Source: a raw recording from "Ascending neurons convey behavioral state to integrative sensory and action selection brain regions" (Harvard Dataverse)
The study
A screen of Drosophila ascending neurons, which project from the ventral nerve cord to the brain. Their axons are imaged in cross-section in the neck connective while the tethered adult female behaves on a ball.

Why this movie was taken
It is one of 50 driver-line recordings, collected to compare neural activity with behaviour. Different lines label different neurons and are not each other's controls. SS41822 split-Gal4 drives OpGCaMP6f (cyan, calcium) and tdTomato (red, activity-independent); overlap looks whitish. Top: side camera, fly facing right, scale unknown. Bottom: simultaneous two-photon image, about 0.13 µm/pixel horizontally, vertical scale unknown. White outlines and magenta numbers are burned-in axon ROI marks. It runs 0 to 9.97 s at 30 frames/s, but the two-photon image updates only about 4.3 times/s. No CO2 puff is recorded. The excerpt (seconds 12-22 of a 190 s composite) was picked automatically from fluorescence traces. The panel is noisy, compressed and not dF/F, so small changes may be hidden; black or warped margins are probably padding or motion correction. The fastest leg steps are barely resolved.

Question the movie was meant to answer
What does the fly do, and does fluorescence in the labelled axons change in relation to its behaviour?

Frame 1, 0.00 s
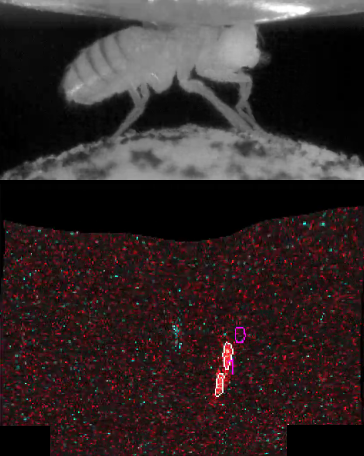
Ascending neurons have their cell bodies and dendrites in the ventral nerve cord, the fly's counterpart of a spinal cord, where they can sample leg sensory and motor circuits. Their axons run through the neck connective and carry that information to the brain, which can use it to keep track of what the body is doing. Here SS41822 labels axons cut in cross-section as they pass through the neck, while the tethered fly is free to move its legs on the ball. When spikes open voltage-gated calcium channels, calcium binds OpGCaMP6f and its fluorescence rises, whereas tdTomato should stay steady and so marks where the axons are and reveals tissue movement. The recording asks whether calcium in these axons follows particular behaviours.

At the start, the fly is supporting itself with its visible legs on the ball, the hind leg reaching back and the middle and front legs well forward. One frame cannot tell a standing posture from a step in progress. Both outlined axon profiles, 0 and 1, are dominated by tdTomato with little OpGCaMP signal, so their calcium is probably low. A faint speckled patch of OpGCaMP-channel signal lies outside the outlines, near the axons; it could be another, weakly labelled process or autofluorescent tissue.

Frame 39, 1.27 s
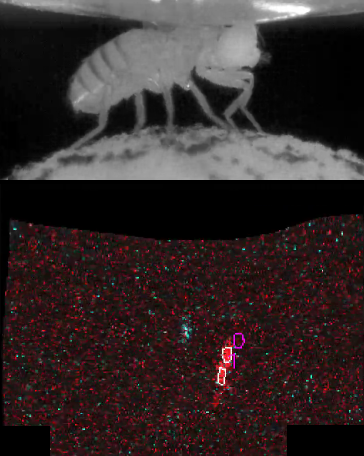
The fly is walking, with its legs cycling quickly between stance and swing. Within 0.2 s the legs have shifted and the ball's surface pattern has moved toward the tail, as expected when stance legs push the body forward. A foreleg is reaching ahead by 0.40 s, another is extended at 0.80 s, both are down by 0.93 s, and a foreleg is out again at 1.17 s and down by 1.27 s, so the forelegs are making repeated steps. The drive is not steadily forward: the ball's pattern runs headward from about 0.57 to 0.93 s and then tailward again from about 1.07 to 1.23 s, so the fly is probably turning or stepping back between forward strides. Central pattern generators and leg proprioceptors in the ventral nerve cord probably coordinate this.

Axons 0 and 1 stay dominated by tdTomato, and their OpGCaMP signal fluctuates around one low level without a clear rise, so stepping does not seem to drive these neurons strongly. Their tdTomato profiles shorten at the 1.17 s refresh, most likely because the connective moved through the imaging plane. The unoutlined patch near the axons keeps OpGCaMP signal at every refresh, with only weak tdTomato; with the fly walking throughout, a steady activity cannot yet be told from autofluorescence.

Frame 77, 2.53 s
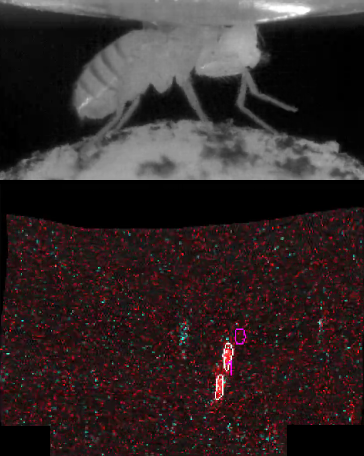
The fly keeps walking, with its legs moving between support and swing. The forelegs make separate quick steps: at 2.37 and 2.50 s one is out ahead, while at 2.30 and 2.43 s both are on the ball, so the forward reaches are step swings and not one held leg. A middle leg is also lifted at 1.90 s. The ball is driven unevenly. Its pattern runs headward from about 1.73 to 1.90 s and more slowly from 2.07 to 2.23 s, then clearly tailward from 2.27 to 2.53 s, which suggests that turning or backward steps alternate with forward strides.

Axons 0 and 1 still show only fluctuations around the same low OpGCaMP level; the palest refresh, at 2.10 s, does not last. Sustained walking therefore probably does not excite these neurons. Their tdTomato profiles lengthen again by the 1.40 s refresh, supporting movement of the connective as the cause of the shortening. The unoutlined patch near the axons remains visible in the OpGCaMP channel at every refresh of the walk.

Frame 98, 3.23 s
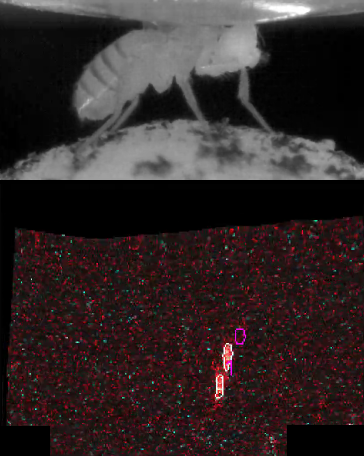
The fly has stopped walking and now stands. The foreleg that was reaching ahead at 2.53 s is down by 2.57 s, and the visible legs then hold nearly the same posture to 3.23 s while the ball's pattern stays almost fixed. Standing still requires work: leg motor neurons probably keep the muscles tonically active, with load and joint-angle feedback holding the posture while the stepping rhythm is off. In other work, one class of ascending neuron drives halting itself (PMC11446846), so an ascending axon could report a halt or help cause one.

The two axons begin to pale after the halt. Averaged over both, OpGCaMP brightness is still at its walking level at 2.57 s, about 10% above it at 2.80 s and 30% above it at 3.03 s, while tdTomato holds steady. That is small against the noise, but it is the first hint that calcium rises when walking stops. The unoutlined patch near the axons does the opposite: its OpGCaMP signal dims at 2.80 s and is almost gone at 3.03 s, within half a second of the halt, while its weak tdTomato changes much less. Falling calcium in a walking-active process fits this better than the process simply leaving the imaging plane, although the tissue field also shifts.

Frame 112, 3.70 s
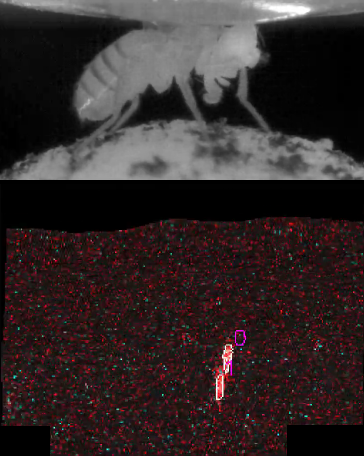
The standing fly extends its proboscis. It starts to drop below the head between 3.23 and 3.30 s, is well out by 3.47 s and stays extended to 3.70 s, while the visible legs stay planted and the ball hardly moves. In other work, motor neurons in the brain's subesophageal zone drive the muscles that swing out the rostrum and unfold the haustellum (PMC7316511). That circuit is probably active here while the stepping rhythm is off. No food is visible, so the extension may be spontaneous, though its trigger cannot be seen.

The axons are paler than during walking at both refreshes. At 3.27 s, as extension begins, axon 1 turns whitish and OpGCaMP signal appears in the gap between the two axons; at 3.50 s axon 1 falls back and axon 0 is the paler one. Averaged over both, OpGCaMP brightness is about 40% above its walking level each time. Because the signal had already begun to rise before the proboscis moved, the rise may belong to standing, and the extension need not be its cause. The switch between axons from one refresh to the next is within what noise could produce.

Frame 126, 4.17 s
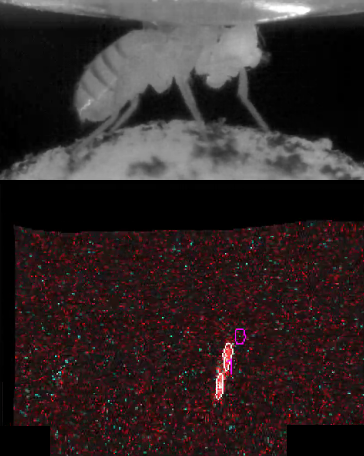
The fly pulls its proboscis back in while it goes on standing. The proboscis is still well out at 3.77 s, shortens from about 3.80 to 3.87 s and is folded under the head by 4.10 to 4.17 s, so the whole extension lasts roughly 0.8 s. The visible legs and the ball barely move. In other work, separate motor neurons retract the rostrum (PMC7316511), so retraction here is probably active, with the extension drive switched off. The leg posture appears to be held independently of this.

Axons 0 and 1 stay paler than they were during walking. Their averaged OpGCaMP brightness is about 35% above the walking level at 3.73 and 3.93 s and about 50% above it at 4.17 s, when axon 1 is as pale as at extension onset. The signal therefore outlasts the extension, which favours a link with standing over a response to the proboscis movement. An unoutlined patch appears at 4.17 s well away from the axons. It is not where the walking-phase patch lay, so it is probably another structure brought in by the shifting tissue field; the near patch stays dark.

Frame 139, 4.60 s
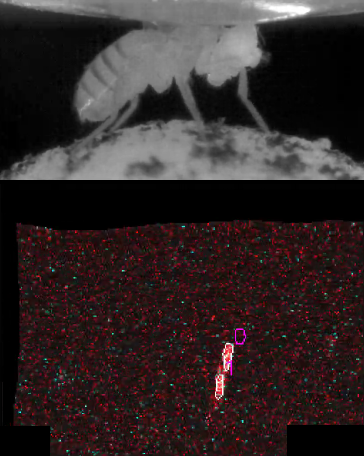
The fly goes on standing quietly with its proboscis folded away, and the legs and ball stay in place through 4.60 s. The proboscis extension was therefore followed by neither a second extension nor renewed walking, at least so far. Tonic leg motor output and proprioceptive feedback are probably still holding the posture.

The two-photon image refreshes once here, at 4.40 s, and both axons remain paler than in the walk, with averaged OpGCaMP brightness about 40% above the walking level. With no proboscis or leg movement to account for it, raised calcium now looks tied to the stationary state itself, although one refresh is a thin sample. The patch far from the axons dims in both channels as the tissue field shifts, which fits movement through the imaging plane, while the near patch that was present during walking stays absent.

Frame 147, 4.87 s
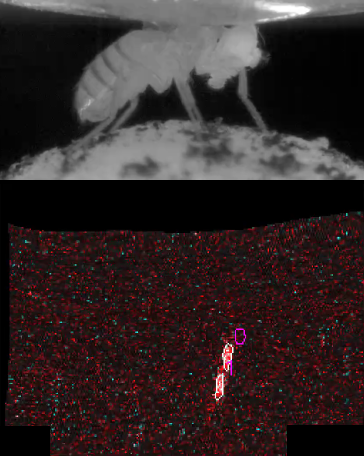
The fly ends its rest with a small postural shift. It holds still until about 4.77 s. By 4.83 to 4.87 s the mouthparts hang lower beneath the head, the two middle legs separate slightly in view, and the ball's pattern moves a little tailward with the planted foreleg tip. No leg is visibly lifted, so the stance legs are probably pushing on the ball while their feet stay in place. The rostrum may be starting a second extension, although a change in head pitch could also expose the mouthparts. Proboscis motor neurons in the brain and leg motor neurons in the ventral nerve cord are probably both changing their output, perhaps as preparation to move.

The two-photon image refreshes only around 4.63 to 4.67 s, before the movement appears. At that last resting sample both axons are equally pale, with OpGCaMP brightness about 50% above the walking level, so calcium is probably still raised at the end of the rest. The next refresh will show whether it changes as the fly starts to move.

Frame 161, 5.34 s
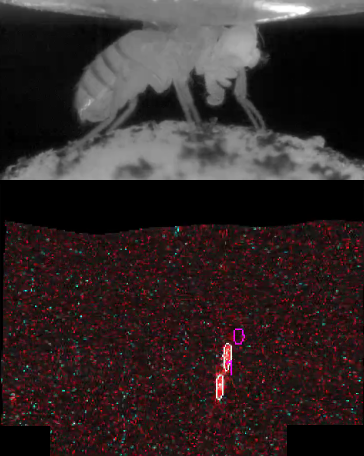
The standing fly is extending its proboscis a second time, and the lowered mouthparts at 4.87 s were the start of it. The proboscis drops quickly by 4.93 to 5.04 s and then stays out to 5.34 s, as expected if its motor neurons first drive the swing and then hold the extension. The feet stay planted and, after a small tailward creep that ends by about 5.0 s, the ball is still. The two forelegs gradually separate in view. That is probably a small postural adjustment, and not a step.

This extension brings no calcium rise; if anything the axons dim. Their averaged OpGCaMP brightness drops from about 50% above the walking level in the preceding rest to about 18% above it at 4.90 and 5.13 s, in both axons, with tdTomato steady. The onset of movement may therefore reduce the activity that builds up at rest. The first extension showed no such dip, and two refreshes are near the noise, so this needs a repeat.

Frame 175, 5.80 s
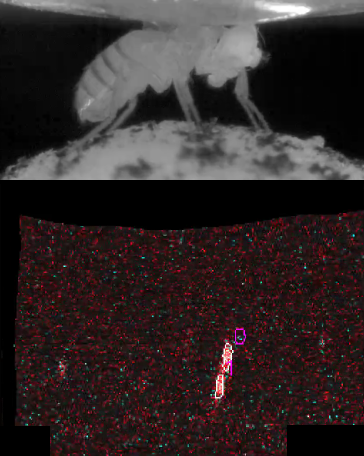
The fly retracts its proboscis for the second time and goes on standing. The proboscis is still well out at 5.40 s, shortens through 5.50 and 5.57 s, and is mostly folded under the head by 5.74 to 5.80 s. This second bout lasts roughly 0.9 s, close to the first, so the same extend, hold and retract motor program in the brain probably ran twice. The foreleg tips edge slightly forward, but the middle and hind legs stay planted and the ball hardly turns, so leg output again appears largely independent of the mouthparts.

The axons pale again as the bout ends. OpGCaMP brightness averaged over both is about 40% above the walking level at 5.37 s, with the proboscis still out, and about 65% above it at 5.60 s, during retraction, while tdTomato does not rise with it. Calcium is probably recovering toward its resting level after the dip at extension onset, although a response to retraction itself cannot be excluded. A small patch far from the axons appears in both channels, which fits tissue moving into the imaging plane better than neural activity.

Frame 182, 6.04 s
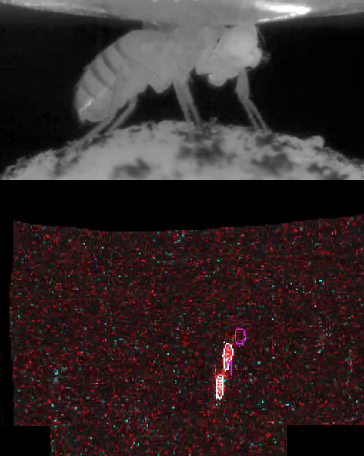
The fly goes back to quiet standing after its second proboscis bout. The mouthparts stay folded under the head, the feet stay planted and the ball does not visibly turn through 6.04 s. The extension drive has probably switched off again, while tonic leg motor output holds the posture. As after the first bout, retraction has led neither straight into another extension nor into walking.

The two-photon image refreshes only once, by 5.84 s. Axon 1 is at its palest so far, with OpGCaMP brightness nearly twice its walking level, while axon 0 is only slightly above its own; together they stand about 55% above walking. Raised calcium therefore continues at rest, but the two axons do not move in step from one refresh to the next, so the difference between them may be noise. The distant unoutlined patch loses most of its tdTomato signal at this refresh and leaves faint OpGCaMP-channel speckle as the tissue field shifts. Falling calcium would not remove tdTomato, so this supports movement through the imaging plane.

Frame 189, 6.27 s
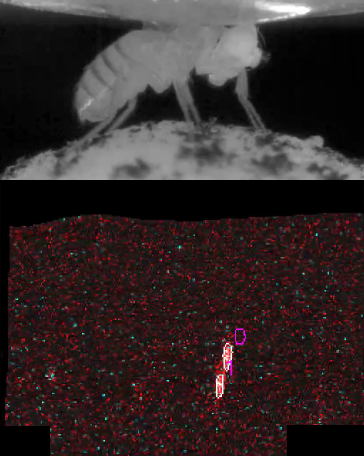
The fly goes on standing quietly, with its proboscis folded, its feet planted and the ball not visibly turning through 6.27 s. Tonic leg motor output and feedback from leg proprioceptors are probably still holding the posture. About half a second has now passed since the second retraction without a third extension or any walking, so the two proboscis bouts have not continued as a steady rhythm.

The two-photon image refreshes by 6.07 s and again by 6.27 s, adding two resting samples. OpGCaMP brightness averaged over axons 0 and 1 is about 33% and then 60% above the walking level, with tdTomato unchanged, so these axons do not look as they did during walking: their calcium is probably higher at rest. The distant unoutlined patch is lost at the first refresh and returns in both channels at the second as the tissue field shifts, although the fly's posture does not change. This fits tissue moving through the imaging plane better than a signal tied to behaviour.

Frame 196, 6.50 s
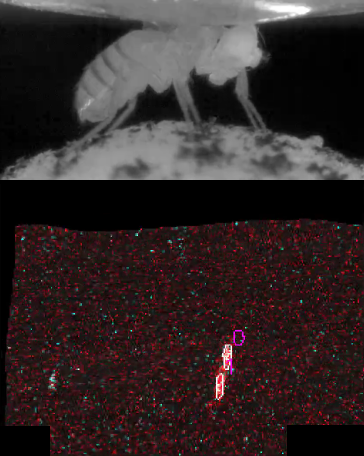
The fly stays in quiet standing, with no visible change in its legs, folded proboscis or the ball through 6.50 s. Its leg motor output is probably still tonic, and roughly 0.7 s have now passed since the second retraction without another extension or a step.

The two-photon image refreshes once, by 6.50 s. Axon 0 is now about twice as bright in OpGCaMP as during walking and axon 1 about a quarter brighter, with tdTomato no higher, so quiet standing looks like a state of raised calcium in these neurons, most clearly in axon 0. The distant unoutlined patch becomes more distinct and elongated, in both channels but with OpGCaMP prominent, as the tissue field shifts. Because the fly is motionless, this brightening has no matching behaviour; tissue moving into the imaging plane is the likelier cause, although spontaneous activity in an unidentified process cannot be ruled out.

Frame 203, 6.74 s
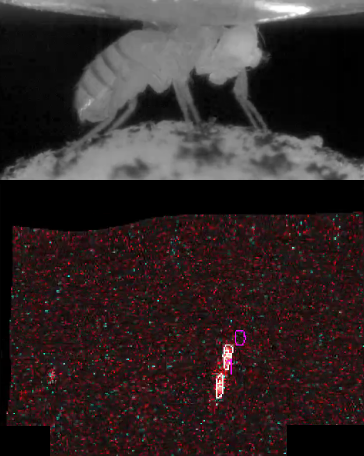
The fly goes on standing with its proboscis folded, its feet planted and the ball still, now about 0.9 s after the second retraction. One foreleg's bend may shift slightly by 6.74 s without its tip moving. That would fit a small correction of leg muscle tone, but it is too slight to call the start of a movement.

The two-photon image refreshes once, by 6.74 s, and the axons reach their palest point so far. OpGCaMP brightness is about twice the walking level in axon 0 and about 1.6 times in axon 1, while tdTomato is unchanged. After about a second of undisturbed standing, calcium in both neurons has probably climbed well above its walking level. The distant unoutlined patch changes from prominent OpGCaMP-channel signal to a mostly tdTomato speckle as the tissue field shifts. Simply leaving the imaging plane should dim both channels together, so movement alone does not fully explain this. A different part of the tissue entering the plane, photon noise or a small calcium fall are all possible, and no behaviour accompanies the change.

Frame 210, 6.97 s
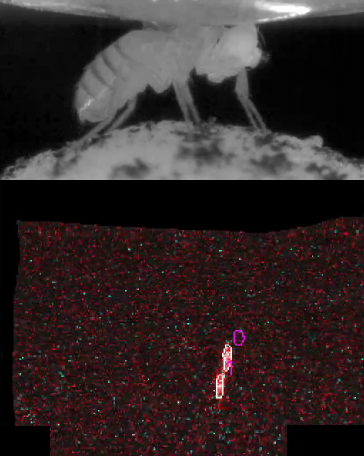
The resting fly begins to move its mouthparts again, about a second after the second retraction. The folded proboscis holds still to 6.80 s, but by 6.87 s the tissue under the head has spread forward toward the foreleg, and it keeps this shape to 6.97 s. The feet stay planted and the ball does not turn. Proboscis motor neurons in the brain are probably shifting the rostrum while tonic leg output continues. This could be the start of a third extension, but the mouthparts have not dropped, so a small adjustment that stops here is also possible.

The two-photon image refreshes only at 6.97 s, about 0.1 s after the movement appears. Axons 0 and 1 are less pale than at 6.74 s but still about 50% above their walking level in OpGCaMP, so calcium may be starting to fall as the mouthparts move; a single step of this size could also be noise. The distant unoutlined patch is lost in both channels as the tissue field shifts, which fits tissue leaving the imaging plane better than falling calcium.

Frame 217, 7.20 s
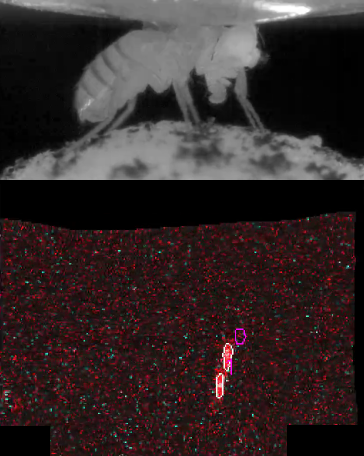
The standing fly extends its proboscis a third time, so the mouthpart movement at 6.87 s was the start of a full extension. The proboscis begins to drop by 7.04 s, is well out by 7.14 s and stays out to 7.20 s, while the feet stay planted and the ball does not turn. Proboscis motor neurons in the brain have probably swung out the rostrum and are now holding it, with leg output again unaffected. The three onsets are about 1.5 and then 2 s apart, which suggests repeated but irregular bouts. With no food visible, the trigger is still unknown.

The two-photon image refreshes only at 7.20 s, during the early hold, and both axons have dimmed sharply: OpGCaMP brightness is within about 10% of the walking level, down from about 50% above it at 6.97 s, while tdTomato is steady. This repeats the dip at the second extension, so the start of an extension may interrupt the activity these neurons show at rest. The first extension had no dip, so the link is not fixed, and tissue movement could contribute.

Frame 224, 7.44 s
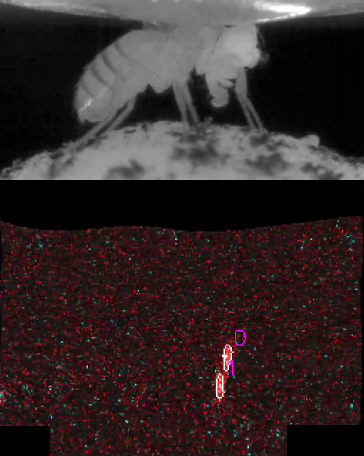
The fly holds its third proboscis extension. The mouthparts stay out through 7.44 s, about 0.4 s after they began to drop, and the tip reaches slightly lower by the end, so the proboscis motor neurons are probably still active and may be adding a little more extension. The feet stay planted and no step begins; the ball's pattern shifts only marginally tailward, which would fit a slight adjustment of leg force while the posture is held.

The two-photon image refreshes only at 7.44 s, well into the hold. OpGCaMP brightness in axons 0 and 1 has edged up to about 20% above the walking level, well below the peak of the preceding rest. The dip at extension onset therefore continues with at most a slight recovery, and there is no sign of a delayed excitation by the held extension.

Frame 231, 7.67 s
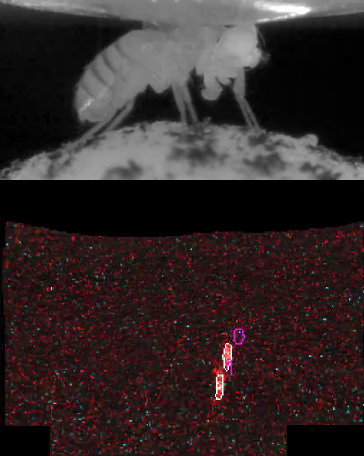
The fly starts to retract its proboscis for the third time. The proboscis is still well out at 7.54 s, begins to shorten by about 7.60 s, and by 7.64 to 7.67 s is shorter with its tip swung back toward the thorax, though not yet fully folded. Retraction starts about 0.6 s after the drop at 7.04 s, close to the first two bouts, so the same extend, hold and retract program is probably running again, with retractor motor neurons taking over from the extension drive. The foreleg tips edge slightly backward while the other legs stay planted and the ball hardly turns, probably a small postural adjustment and not a step.

The two-photon image refreshes only at 7.67 s, just after retraction starts. OpGCaMP brightness in axons 0 and 1 is about 30% above the walking level, continuing the gradual recovery from the dip at extension onset without a separate jump at retraction. Some tdTomato signal now lies just outside axon 1's outline, which fits tissue movement.

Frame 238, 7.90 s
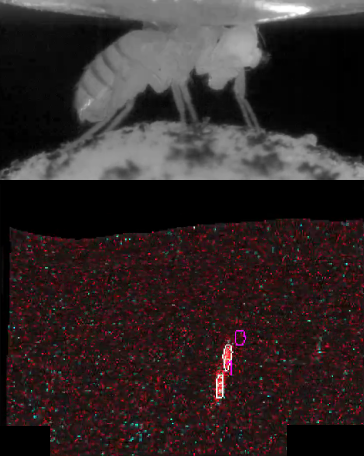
The fly completes its third proboscis retraction and goes on standing. The proboscis keeps shortening through 7.70 and 7.74 s and is mostly folded under the head by 7.84 to 7.90 s, so this bout lasts roughly 0.8 s from the drop at 7.04 s. Three bouts of similar length but uneven spacing suggest that the brain's extend, hold and retract program is stereotyped once started, while its trigger is irregular. The feet stay planted and the ball hardly turns, so leg output is probably still tonic.

The two-photon image refreshes only at 7.90 s, just as folding ends. Axons 0 and 1 hold at about 30% above their walking OpGCaMP level, so retraction brings no further change of its own. The tdTomato beside axon 1's outline recedes as the tissue field shifts, supporting movement. A faint patch in view at this refresh lies on the other side of the axons from the distant patch seen earlier, so it is a different structure and says nothing about retraction.

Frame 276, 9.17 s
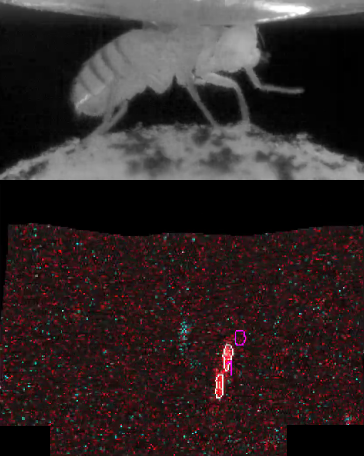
The fly stops standing and starts walking again, with no fourth proboscis extension in view. It holds still to 8.50 s, and at 8.54 s a foreleg reaches ahead and a middle leg is lifted while the ball has edged only slightly tailward. The ball then runs tailward to about 8.84 s and back headward from about 8.97 to 9.14 s, so forward strides are again mixed with turning or backward steps. Descending commands from the brain have probably released the stepping circuits, so legs swing first and stance legs then drive the ball.

The axons brighten in OpGCaMP while the fly rests and dim once it walks. Averaged over both, they stand about 50% and 65% above their earlier walking level at 8.14 and 8.37 s, about 40% above it at 8.60 and 8.84 s, and back at it by 9.07 s, with tdTomato steady. A fall over about half a second fits calcium dropping after activity stops, with the indicator's own decay adding delay. The unoutlined patch near the axons returns faintly at 8.60 s and fully by 8.84 s, in the place it held during the first walk. Its OpGCaMP signal rises while the weak tdTomato there stays the same, so walking probably activates this process, although the tissue field shifts too.

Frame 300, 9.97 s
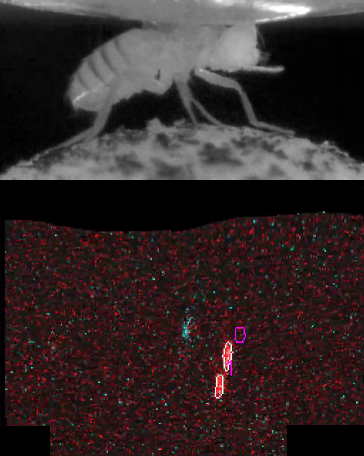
The fly keeps walking, but unevenly. A foreleg reaching ahead at 9.17 s is lowered to the ball by about 9.30 s while the ball stands still. The ball then turns strongly tailward from about 9.37 to 9.53 s as a foreleg reaches out repeatedly. Its landmark moves headward briefly at about 9.60 to 9.67 s and more from 9.84 to 9.97 s, when folded limbs give way to another forward reach. The legs may have pulled back, braked or turned the fly, so the stepping circuits are probably not producing a steady forward gait.

Axons 0 and 1 stay at their low walking level, within about 10% of it at 9.30, 9.54 and 9.77 s, so renewed stepping has removed the OpGCaMP signal that built up at rest. The near patch is bright at every refresh despite large tissue shifts, as in the first walk. Across the excerpt the outlined axons are brighter in OpGCaMP when the fly stands and the near patch when it walks. One standing period between two walks is enough to show the association, not to prove its cause.

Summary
Ascending neurons carry information from leg and body circuits in the ventral nerve cord through the neck to the brain. Spikes should raise OpGCaMP6f fluorescence in their axons, while tdTomato reports axon position whatever the activity.

The fly walked unevenly until about 2.6 s, with forward strides mixed with turns or backward steps, then stood with planted legs, probably under tonic motor output and proprioceptive feedback. While standing it extended its proboscis three times, starting at about 3.3, 4.8 and 6.9 s, each for roughly 0.8 to 0.9 s. Brain motor neurons probably ran an extend, hold and retract program while leg output stayed nearly constant. Stepping resumed at about 8.5 s and continued to 9.97 s.

Axons 0 and 1 stayed dominated by tdTomato, but their OpGCaMP signal changed with behaviour. It was low during walking, rose within about half a second of the halt, peaked in quiet standing at 6.74 s, dipped at the second and third extensions and returned to the walking level about half a second after stepping resumed.

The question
The movie answers largely yes. The fly walks (0 to 2.6 s and after about 8.5 s), stands, and extends its proboscis three times (out at 3.47, 5.04 and 7.20 s).

In displayed brightness, OpGCaMP averaged over both axons is about 45% higher in quiet standing than in walking, with extension in between, and both axons show it. tdTomato shows no matching increase, which argues against better focus or less movement as the cause, although it is saturated inside the axons. The return to the walking level at 9.07 s argues against slow drift. The simplest reading is that these neurons are more active when the fly is stationary, or are suppressed by walking.

Extension does not excite them. Brightness falls at the second and third onsets (4.90 and 7.20 s), but not at the first, when it was still rising after the halt. Single refreshes are noisy (about 11% spread during walking), there is only one standing period, and the image is not dF/F.

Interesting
1. The proboscis bouts have similar durations but uneven spacing, and all occur during standing. In other work, a feeding pathway that drives extension also recruits neurons that halt walking (PMC11446846), so the two may exclude each other here. Confidence is high for the bouts, low for inhibition, with only three. Score the full recording and other flies, then silence candidate halting neurons.

2. The unoutlined patch near the axons has strong OpGCaMP signal in walking and almost none in standing, while its weak tdTomato persists. This fits a faintly labelled process active during walking, opposite to axons 0 and 1. The patch seen far from the axons at 4.17 and 6.50 s is a separate structure that comes and goes in both channels, as moving tissue would. Confidence is high for the association, moderate for activity. Volumetric imaging and GFP controls would test it.

3. If the outlined axons are rest-active, they could report a halt to the brain or help maintain it; ascending neurons that drive halting are known (PMC11446846), but nothing here identifies these as that type. Confidence is moderate for the link with standing, low for the dip at extension. Compare many walk-to-rest transitions, then activate and silence the line.

4. The abdomen hangs lower while the fly stands (4.17 to 7.20 s) than while it walks (0.00, 9.97 s), and lowers gradually as the first walk ends. Abdominal motor tone may change with behavioural state and shift neck tissue. Confidence is moderate for posture, low for cause. Track abdominal angle against tissue displacement, or restrain the abdomen.

